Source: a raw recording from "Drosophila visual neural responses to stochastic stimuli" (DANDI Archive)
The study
The authors alter ion channel expression in single cell types of the fly motion-detection circuit and ask how the timing of these inputs sets the speed tuning of motion detection. T4 (light edges) and T5 (dark edges) are direction-selective; CT1 is an amacrine cell that inhibits T4.

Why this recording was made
It is one of many across genotypes, and was not chosen for what it shows. A living female fly carries RNAi against the calcium channel cacophony in CT1; T4 and T5 express GCaMP6f (brighter when calcium rises). Two-photon imaging of the optic lobe, 930 nm. Left: fluorescence, fixed contrast. Right: dF/F against each pixel's 25th percentile in this clip, black -28.2%, white +513.4%. The session included isolated bars, but what was shown during this clip and when is not stored. First 780 of 12762 raw frames, 4 averaged per frame: 195 frames, 0 to 59.69 s, about 0.31 s apart, assuming 13 Hz (the series header says 3 Hz, taken as an error). 1 px smoothing; apparently already motion-corrected, so black margins and jumps may appear; bleaching uncorrected. Stripes or uniform flicker are probably stray stimulus light. Scale not recorded; view may be rotated or mirrored.

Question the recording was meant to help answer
How do T4 and T5 cells respond to visual stimuli when cacophony is targeted in CT1, compared with controls?

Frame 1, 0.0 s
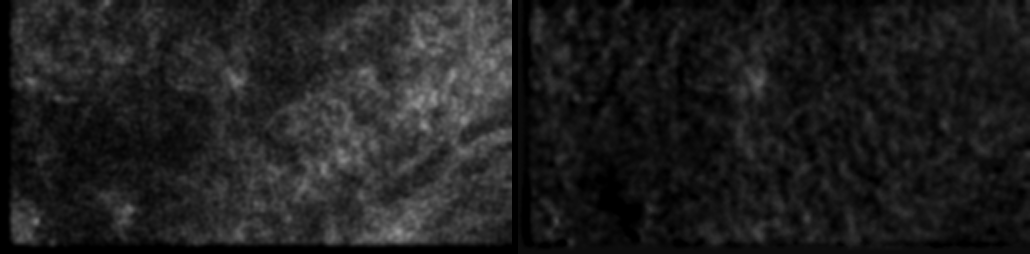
T4 and T5 are the fly's first direction-selective neurons for light and dark edges. From anatomy elsewhere, T4 dendrites lie in medulla layer 10 and T5 dendrites in lobula layer 1, and both send axons to four lobula plate layers, each serving one motion direction. Each cell compares signals from neighbouring points in visual space that arrive with different timing. CT1, a wide-field GABAergic amacrine cell with one terminal per column, contacts T4 dendrites at their base, alongside GABAergic C3 and Mi4. It also contacts T5, where it is the only inhibitory columnar input (PMC6338461). Cacophony is the pore-forming subunit of the main presynaptic calcium channel, so its RNAi should weaken or retime release from CT1, and could alter T5 as well as T4. The question is whether that changes the strength, duration or speed tuning of their responses.

At this moment the population is mostly quiet. Resting GCaMP6f outlines textured neuropil, including a broad band split by a dark cleft, but I cannot confidently assign its layers. Most of this neuropil sits near its own low calcium level in dF/F. One small cluster of processes is modestly raised, probably a few neurites with residual or spontaneous calcium, though noise in a single dim frame could contribute. CT1 is unlabelled, so any effect on it must be inferred from T4 and T5.

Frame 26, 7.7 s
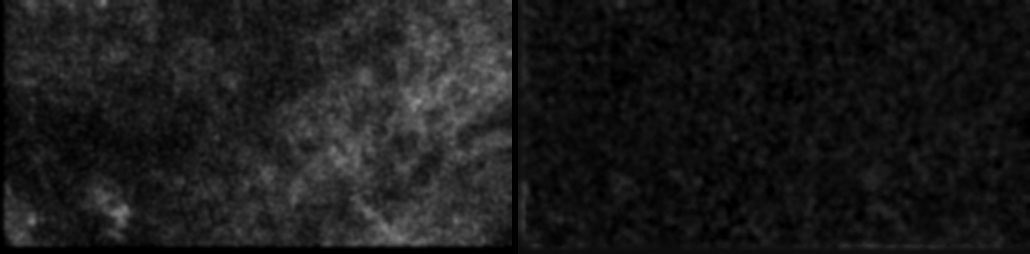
The T4/T5 neuropil first brightens broadly and briefly, then a small group of neurites probably has its own calcium transient before the population falls quiet. At 0.3 s GCaMP6f rises by roughly a third to a half across the broad band and the cluster raised at 0.0 s, while tissue farther from the band hardly changes; this relaxes over about two seconds. Such a diffuse rise at the very start could be a response to light coming on, including the scanning laser, or tissue settling into focus. Within it, a curved patch near the band's inner end peaks at 1.2 s, reaching about twice its baseline, with a weaker branched process above the band. Both dim by 2.5 s and are near baseline by 3.7 s. Activity this local fits input to a few columns, and its fade reflects calcium clearance plus the indicator's own decay.

The cluster raised at 0.0 s has also faded. A thin straight neurite near the cleft becomes visible at 2.8 to 3.1 s, so slight focal drift may contribute to these changes. From 3.7 to 7.7 s no comparable response appears. If CT1 inhibition is weakened, that has not produced sustained, widespread firing here, but without stimulus times or a control this does not test the knockdown.

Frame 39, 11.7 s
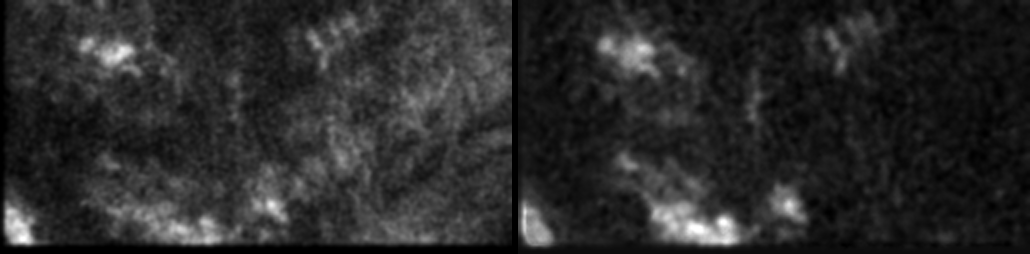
T4 and T5 cells now respond in two phases: recruitment of one small strip of processes, then strong activation of several regions at once. From 8.6 s GCaMP6f rises in a patch at the tissue margin just beyond the broad band's inner end, and by 10.2 s its brightest points reach about fourfold baseline. By 11.1 s the brightest spot has shifted a short way toward the band. A branched process above the band also brightens from about 9.2 s and stays raised. The stepwise shift could be a stimulus crossing neighbouring columns of the retinotopic map, though independent cells switching on would look similar. The correction margin widens and a thin straight neurite comes into view from about 9 to 10.5 s, so a change of focus probably adds to the fainter processes.

Between 11.1 and 11.7 s separate patches ignite: the far end of the lower strip and the tissue corner by 11.4 s, then an upper patch by 11.7 s, several at fourfold baseline, while most of the broad band stays near baseline. Their near-synchrony suggests a shared visual drive, probably reaching dendrites and axon terminals in different neuropils; a faint linear neurite between patches may be a connecting process. These neurons can clearly still respond strongly with cacophony targeted in CT1, but speed tuning cannot be judged without stimulus timing.

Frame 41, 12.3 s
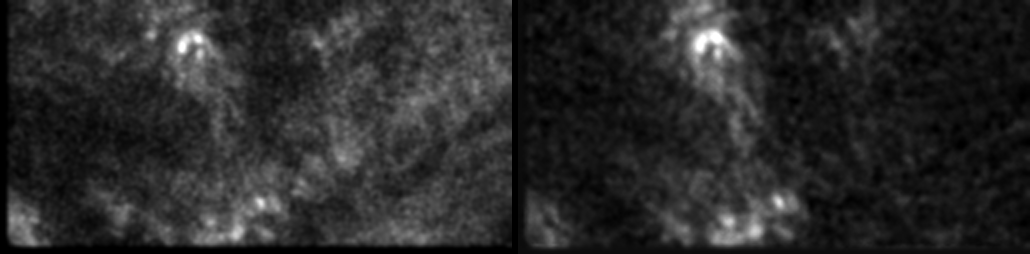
Activity now passes from one group of T4/T5 processes to the next in two separate neuropil regions, which is what a stimulus moving across retinotopic columns would produce. In the upper region, the patch active at 11.7 s dims as its neighbours brighten at 12.0 s, and by 12.3 s the strongest calcium lies farther along in an arch of processes, with strands of neurites extending toward the lower region. There, the peak moves the same way along the active strip while the edge patch fades. Matching shifts in both regions make independent switching less likely, although a sequence of flashed bars could look similar.

The two regions may be dendrites and terminals of related columns, but the frames cannot prove this. Most of the broad band stays near baseline and keeps its position, so lateral movement cannot explain the shift, though some focal change is possible. The first patches fade within about 0.6 s, so CT1 knockdown has not caused prolonged firing in them here.

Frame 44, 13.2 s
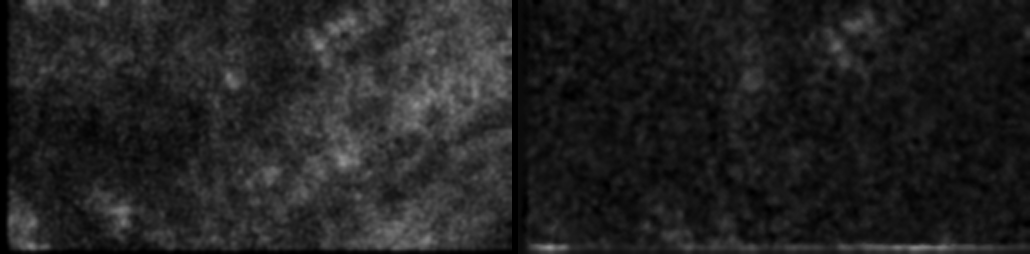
The T4/T5 wave runs to its end and the active cells return to rest, as expected if the stimulus has left the part of visual space they view. In the upper region, calcium keeps advancing: by 12.6 s the arch has dimmed and the peak lies farther along, in a patch next to the strands. That patch is the strongest one left at 12.9 s, and it is close to baseline by 13.2 s. In the lower strip the earliest part is already near baseline at 12.6 s while its middle and far-end patches are still raised; by 12.9 s the far-end patch keeps about a third of its peak, whereas its upper counterpart keeps more than half. The two regions may therefore belong to different cells, or clear calcium at different rates.

The branched process above the band, raised since about 9 s, stays modestly active, so it probably belongs to other cells with a separate drive. It and the broad band hold their positions, so the fade is unlikely to be simple tissue movement. Firing in the wave stops promptly despite CT1 knockdown, but only a control could show whether its duration is normal.

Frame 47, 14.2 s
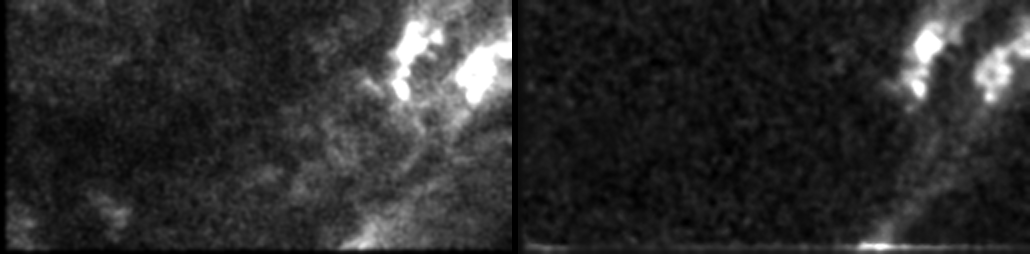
A new group of T4/T5 processes builds a strong calcium response, within half a second of the previous wave ending. At 13.5 s GCaMP6f rises in two neighbouring clusters, first more strongly in the one nearer the edge of the field. By 14.2 s both are several-fold above baseline, and the slower cluster is now the brighter. Its signal begins in one bead-like spot, then appears farther along and fills in between. Continued input, as from a stimulus crossing the cells' receptive fields, probably explains this stepwise growth over about 0.7 s, since GCaMP6f can rise faster. The edge-first order runs against the direction of the preceding wave, so this is probably a new drive rather than that wave carried on.

Faint strands also brighten by 14.2 s between the clusters and an active patch at the tissue margin, probably neurites joining related compartments. A focal shift may contribute, because the broad band's texture changes.

The branched process raised since about 9 s fades toward baseline, so its activity was finite too. Strong excitation persists under CT1 knockdown, but without a control or stimulus record, no gain or loss can be attributed to it.

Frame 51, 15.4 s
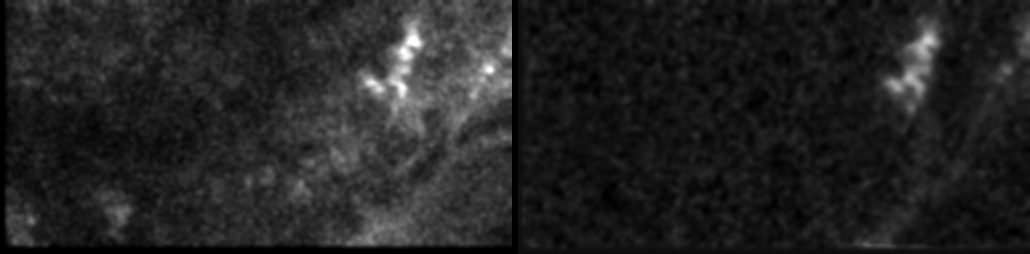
The T4/T5 response now winds down in the order it began: the cluster near the field edge, first to rise, is also first to fall. Its GCaMP6f signal drops markedly by 14.5 s and is nearly gone by 15.1 s, while a patch beyond it at the edge peaks around 14.5 s. Meanwhile the second cluster strengthens, stays high through 14.8 s, and falls clearly only by 15.4 s. This staggered order fits a stimulus passing from one set of receptive fields to the next, though cells preferring different directions or edge polarities could also peak at different times. A short side process of the second cluster fades less than its main trunk, probably because it belongs to a later-driven cell.

As the edge cluster fades, a thin process running from it toward the tissue-margin patch becomes clearer, supporting a neurite link; both dim by 15.4 s. The margin signal itself is less reliable because motion correction can distort it. The second cluster's longer activity could reflect longer drive or weaker inhibition from CT1, which these frames cannot separate.

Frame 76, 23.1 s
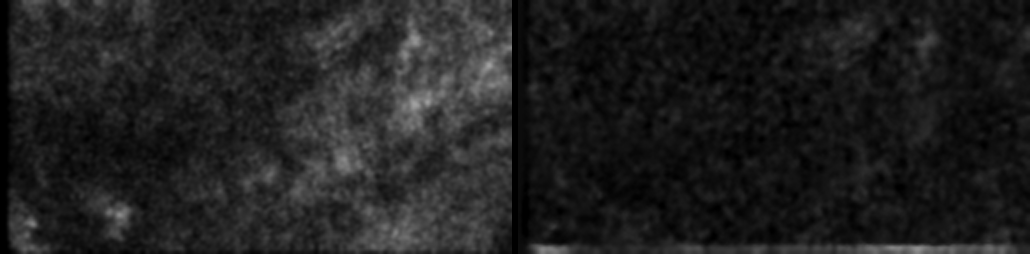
The T4/T5 cells return to rest after the strong response, and a smaller one follows in part of the same cluster. The second cluster's GCaMP6f signal is already weak at 16.6 s and close to baseline by 17.8 s, so most of its calcium clears within about two seconds. Its side process is down to baseline by 17.5 s, while a faint trace of the trunk lingers for another second or more.

Calcium rises again in the trunk from 19.7 s, reaching two- to threefold above rest by 20.0 s. It dips slightly at 20.6 s, peaks again at about 20.9 to 21.2 s in a bead-like spot at the trunk's upper end, and has mostly faded by 22.2 s. The double peak suggests repeated input to the same processes. Neighbours barely join in, so this is probably one or a few cells receiving local drive or firing spontaneously. The branched process above the band rises only weakly around 21 s, when the correction margin widens, so focal drift may contribute there. By 23.1 s the trunk and its neighbour are at most faintly raised, which is too weak to call a response. The cells still return to quiet despite CT1 knockdown.

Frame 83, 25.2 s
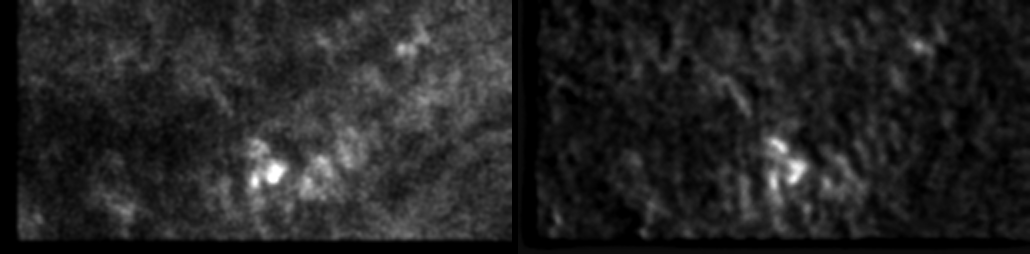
T4/T5 processes in several separate places give brief responses, and then a group at the broad band's inner end probably begins a stronger one. A spot in the outer broad band rises from 23.1 s, peaks by about 23.7 s, is weak again by 24.0 s and brightens once more at 24.9 s. At 23.7 s a small patch at the lower tissue margin also switches on abruptly, to nearly threefold above rest, and fades over about 0.9 s; a dim patch in the upper region follows at 24.3 s. Scattered onsets like these could be a stimulus reaching different receptive fields in turn.

At the inner end, GCaMP6f is only slightly raised at 24.6 s, rises in two bead-like spots at 24.9 s, and by 25.2 s both are stronger and a third process has joined. Neighbouring columns receiving a shared visual drive could recruit processes this quickly.

However, the tissue also moves over these last frames: the correction margins widen and ridges appear across the dF/F, even in quiet areas. The fly probably moved, and a focal change could bring brighter neurites into view. The inner spots far exceed that background, which favours real calcium, but their shapes and the recruitment order are uncertain. Nothing here separates an effect of CT1 knockdown.

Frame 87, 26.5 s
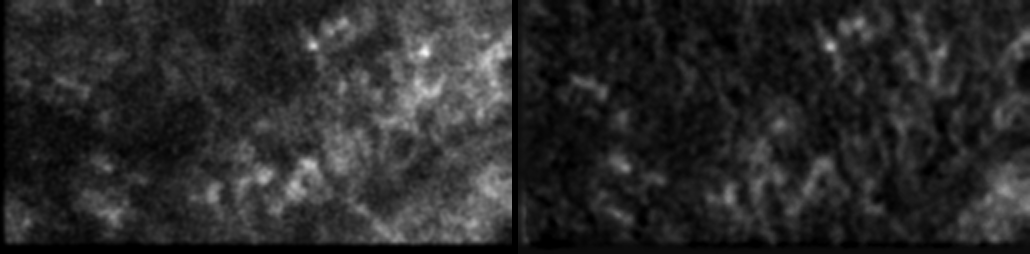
The T4/T5 response at the band's inner end holds near its peak until about 25.8 s and then decays over the next second, probably as its input ends and calcium is cleared. The GCaMP6f signal is as strong in the arched process and trunk at 25.5 and 25.8 s as at 25.2 s, when the ridges seen earlier have largely gone. That strengthens the case for real calcium. The signal begins to drop at 26.2 s and by 26.5 s is well down but not gone. A neighbouring loop-like process, less strongly raised, fades more gradually, perhaps because different columns receive different drive.

From 26.2 s the broad band brightens in raw fluorescence, its cleft becomes hard to follow, and a diffuse patch appears beyond it. New beaded processes also stand out above the band. Because the texture and correction margins change together, the fly has probably moved and a different depth is in focus, although some calcium rise is possible. This shift may distort the decay, so its time course is a poor measure of CT1 inhibition.

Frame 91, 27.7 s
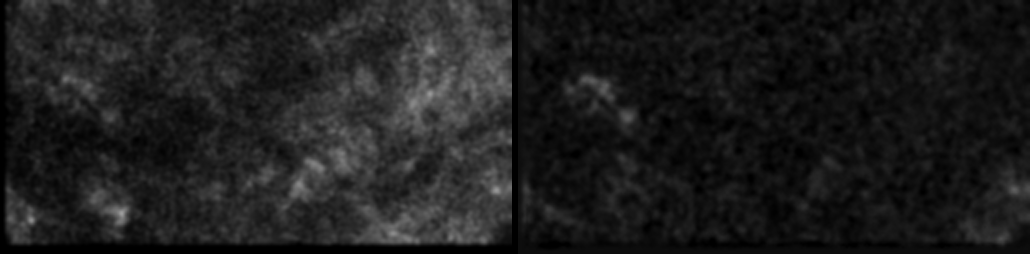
The T4/T5 population mostly returns to rest, while a few processes start a separate, modest response. The arched process at the band's inner end still shows raised GCaMP6f at 26.8 s, then fades to near baseline by 27.7 s, later than its surroundings, so some of its calcium signal was probably real. The beaded processes above the band dim sharply by 26.8 s and are nearly gone by 27.1 s. Because the cleft also becomes clearer, much of the widespread brightening at 26.5 s was probably a brief focal change that is now reversing. The diffuse patch beyond the cleft fades more slowly and leaves weak spots.

Across the dark tissue from the band, another arched process reappears faintly at 27.1 s. Its bead-like end strengthens by 27.4 s, and the arch itself by 27.7 s. Rising while the rest falls favours local drive to one or a few cells, although part of it was already visible at 26.5 s, so returning focus may contribute. Neither change isolates an effect of CT1 knockdown.

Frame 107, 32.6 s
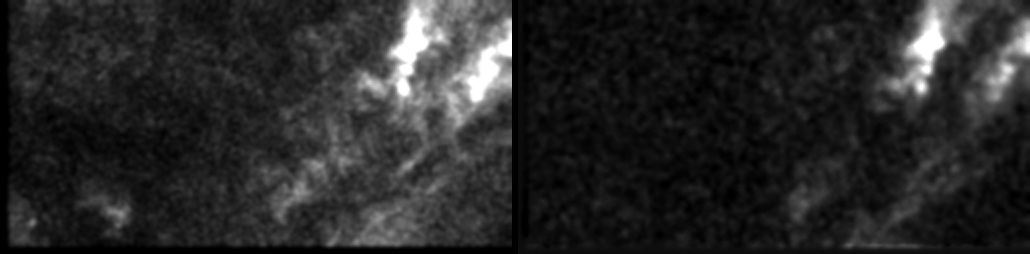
The T4/T5 population falls almost silent, then two groups of processes respond strongly and abruptly. The arched process fades to a trace by 28.6 s, lingers faintly to 29.2 s and is gone by 29.8 s, and a small process at the lower margin flickers on for about half a second at 28.0 s. GCaMP6f then stays near baseline everywhere until 32.0 s, so these cells have little spontaneous activity in this stretch even with CT1 targeted.

At 32.3 s two roughly parallel clusters in the outer broad band are faintly raised, and by 32.6 s both are strongly active, the brighter by sixfold or more at its core, with a quieter gap between them. Such a rise within about half a second in both suggests a shared visual drive, probably to related columns or to two compartments of the same cells. Beads on the brighter cluster look like swellings along neurites. Strands near the cleft and a process at the band's inner end rise weakly; sharper texture there means focus may contribute. The shapes closely match the 14.2 s response, so the same cells were probably driven again, but knockdown effects still need a control.

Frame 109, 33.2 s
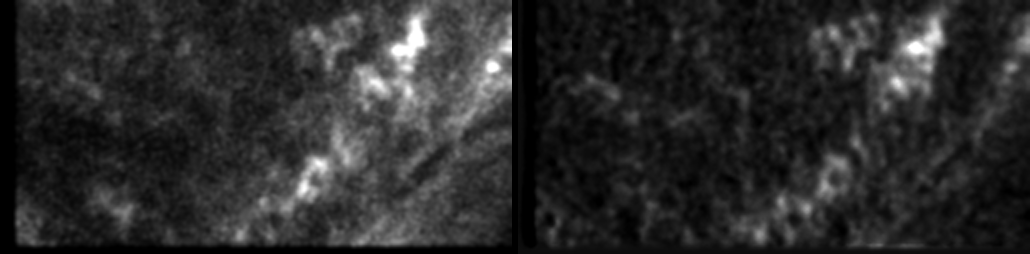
The T4/T5 response now shifts from the cells that fired first to neighbours farther inward, as if the drive were crossing columns. The edge cluster's GCaMP6f signal falls first, already clearly by 32.9 s and leaving mainly a few beads. The brighter cluster holds until 32.9 s and then drops, while its side process strengthens at 32.9 s and stays raised. Loop-like processes just inward of it appear at 32.9 s and are stronger at 33.2 s, and processes along the band's inner end rise over the same frames. The edge-first decline repeats the order seen at 14.5 s, which favours a recurring visual drive.

Thin strands near the cleft, probably neurites, stand out at 32.9 s and fade by 33.2 s. The correction margin widens and weak structure appears even in quiet tissue, so movement probably contributes to the faint new processes, though less plausibly to the clusters' staggered decline. Whether weakened CT1 inhibition broadens this recruitment cannot be judged without a control.

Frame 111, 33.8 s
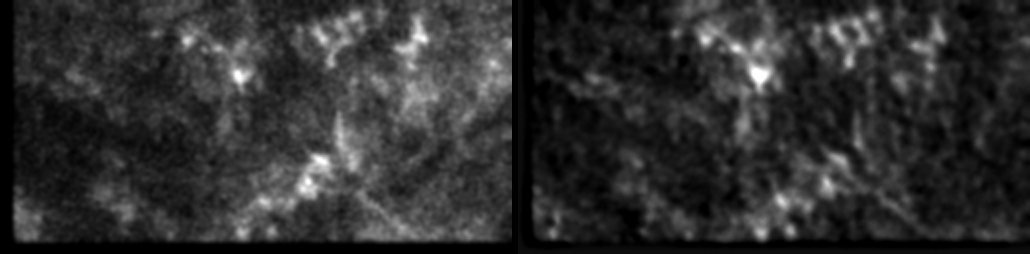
The T4/T5 response continues inward, reaching a third group of processes as the first ones subside. The outer cluster, the most active at 33.2 s, falls to about half that level by 33.8 s, while the loop-like processes next to it grow stronger. Beyond them, across a quiet gap, a few beads rise modestly at 33.5 s. By 33.8 s they line up along a thin neurite that meets an intensely active swelling, probably a varicosity or branch point. Edge, middle and now inner groups have become active in order over about a second, as a stimulus crossing retinotopic columns would predict.

The plane is also shifting: the cleft blurs, and a thin straight neurite appears beside the band's inner end, where active processes hold or weaken slightly. Refocusing could therefore exaggerate the swelling's sudden rise, but less easily explains the ordered sequence. The outer cells begin to quiet promptly despite CT1 knockdown, although part of their dimming may also be focal.

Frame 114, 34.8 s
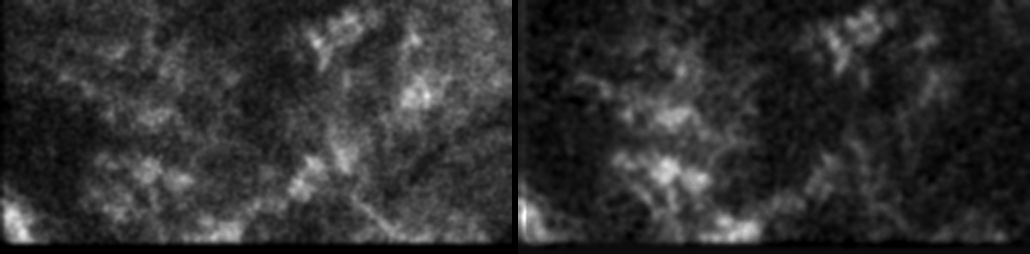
The T4/T5 wave keeps travelling inward, peaking in the third group and then passing to cells beyond it. At 34.2 s GCaMP6f in the swelling rises to or above about sixfold its baseline, and calcium also climbs in the trunk below it. Its neighbour group stays at a similar level, so the 33.8 s rise was probably mainly real calcium. By 34.5 s the swelling has dimmed sharply, while the lower trunk stays active and a curved process farther inward has brightened. By 34.8 s the swelling and trunk keep less than a third of their peak, and two new clusters are active farther on.

The band's inner end shifts in parallel: its outer part fades and its far end brightens by 34.8 s. Two regions shifted together in the 12.3 s wave too, but in the opposite direction, toward the outer band. This swelling lies where that earlier wave peaked at 12.6 s, with a very similar shape, so the same patch of the map responds in sweeps of both directions. This fits a moving stimulus driving two retinotopic regions. The loop-like processes fade more slowly, so local drive or clearance differs. The tissue is still moving and the fine strands blur, so the swelling's fast collapse may be partly focal, and the sudden rise at the tissue corner is unreliable. The decay therefore cannot measure CT1 inhibition.

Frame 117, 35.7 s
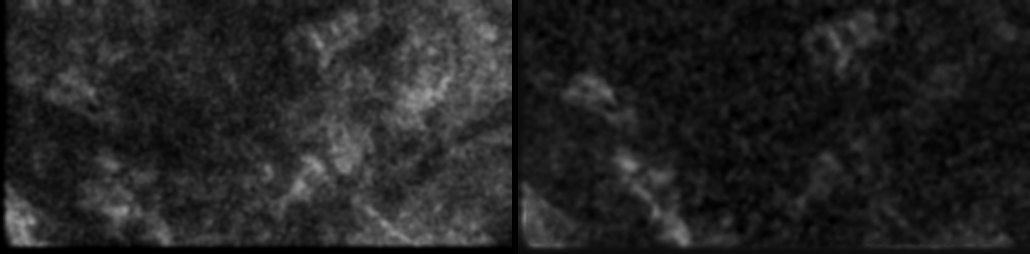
The T4/T5 wave reaches the far end of both active regions and then dies away, as expected if a stimulus has swept across their receptive fields and left. At 35.1 s the two clusters active at 34.8 s weaken on their earlier-driven sides, while GCaMP6f rises in their farther neighbours. By 35.4 s calcium is concentrated in an arched process in the upper region and in one bead in the lower region, and both are much dimmer by 35.7 s. The strip below shifts its activity in the same direction.

A thin neurite appears to run from that bead toward the strip, so the two may be parts of the same cells. The broad band and the loop-like processes keep their positions, so sideways tissue movement cannot explain the sweep, although refocusing may sharpen the final drop. The loop-like processes, driven earlier, are still modestly raised, which again suggests local differences in drive or clearance. Travelling activity clearly survives CT1 knockdown, but this does not show normal direction selectivity or speed tuning.

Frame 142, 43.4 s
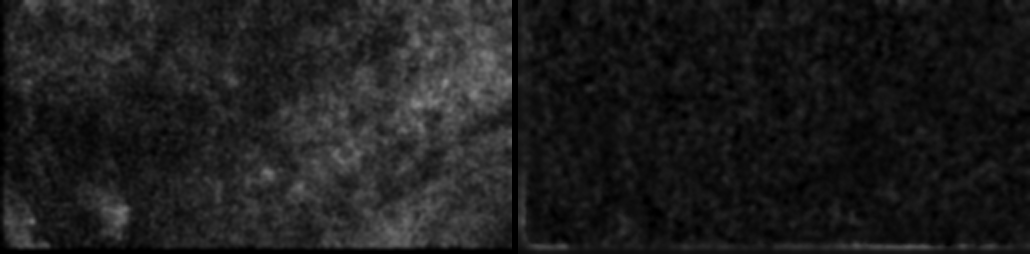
The T4/T5 population falls silent within about a second of the wave's end and stays quiet for over six seconds, probably because no stimulus is crossing these receptive fields. By 36.9 s, GCaMP6f is near baseline in the arched process, the bead, the strip and the slower loop-like processes, so even the longest-lasting activity was finite. The thin straight neurite also disappears from the raw fluorescence, so a return to the earlier focal plane probably contributes to this drop.

Between 38.2 and 43.4 s the broad band and its cleft remain visible, and one small patch near the tissue corner stays bright in raw fluorescence but not in dF/F. That patch probably reflects high resting fluorescence rather than firing. A faint streak beside it at 40.9 s is gone by 41.2 s and is too weak to call a response.

The silence is broken only by tiny events: two small spots far apart brighten together at 41.5 s, to less than twice baseline, and vanish by the next frame, and another near the field edge does so at 42.5 s. They may be single-cell transients or brief shifts in focus. This second long silence supports low spontaneous activity with CT1 targeted.

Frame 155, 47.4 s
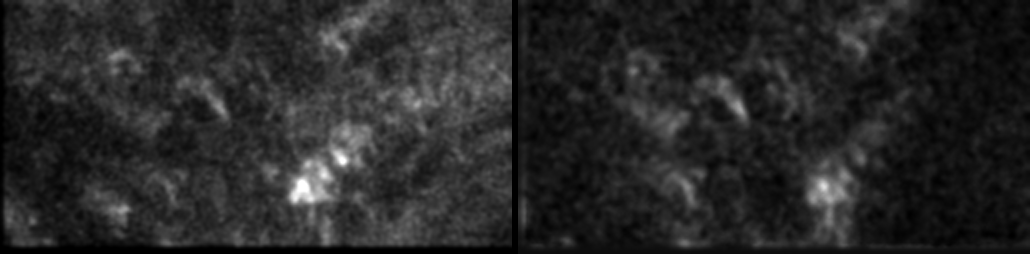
The T4/T5 population ends its long silence with near-simultaneous responses in separate regions, probably because a stimulus has re-entered its receptive fields. Only weak GCaMP6f rises precede this: a small patch at the tissue margin from 44.6 s, faint structure in the outer band at 44.6 to 44.9 s, and a cluster in the broad band at 46.2 s. By 46.5 s this cluster and an elongated process across the dark tissue, which was near baseline one frame earlier, have both risen. By 46.8 s the elongated process reaches five- to sixfold baseline at its brightest, with a weaker strand beside it.

By 47.4 s activity has redistributed. In the band the peak has moved toward the inner end, where a trunk also brightens. The elongated process dims while patches on both sides of it rise, so this region shows no single direction of travel. Mixed direction or edge preferences could explain that, but so could refocusing, because the cleft and fine texture change. The band's earlier cluster stays recognisable, making its shift more credible. Strong, abrupt recruitment recurs with CT1 targeted, but its strength cannot be attributed to the knockdown.

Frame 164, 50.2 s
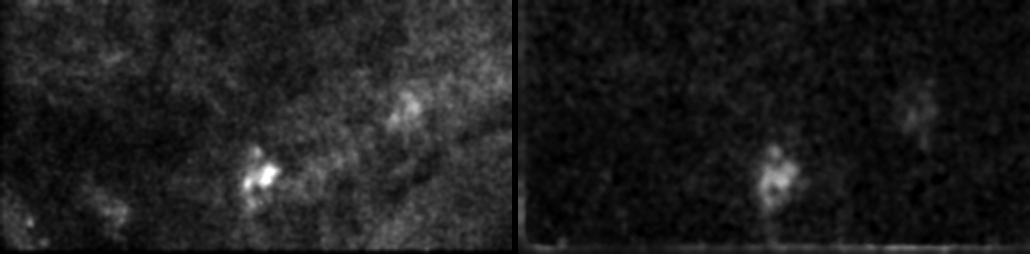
The T4/T5 population first shuts down almost everywhere, then cells along the broad band fire in turn from its middle to its inner end, probably following a new stimulus. By 48.0 s GCaMP6f has halved in the inner-end cluster and its trunk, and most patches across the dark tissue are near baseline; only the elongated process lingers, fading by 49.8 s. At 48.3 s a ring of processes switches on in the band, together with a short branch above it. The ring strengthens by 48.6 s, stays high to 49.2 s and fades by 50.2 s. It is probably several neurites around a non-responding core.

While the ring is still high, two weaker groups farther inward rise, from 48.9 to 49.2 s. The nearer is almost gone by 49.8 s, while the farther becomes a strong beaded cluster by 50.2 s. This order fits drive crossing columns, but the jumps between groups also allow separate flashes.

Unlike earlier waves, no strong parallel response appears across the dark tissue. The correction margins shift, so movement and refocusing may sharpen these changes, and CT1's contribution remains unresolved.

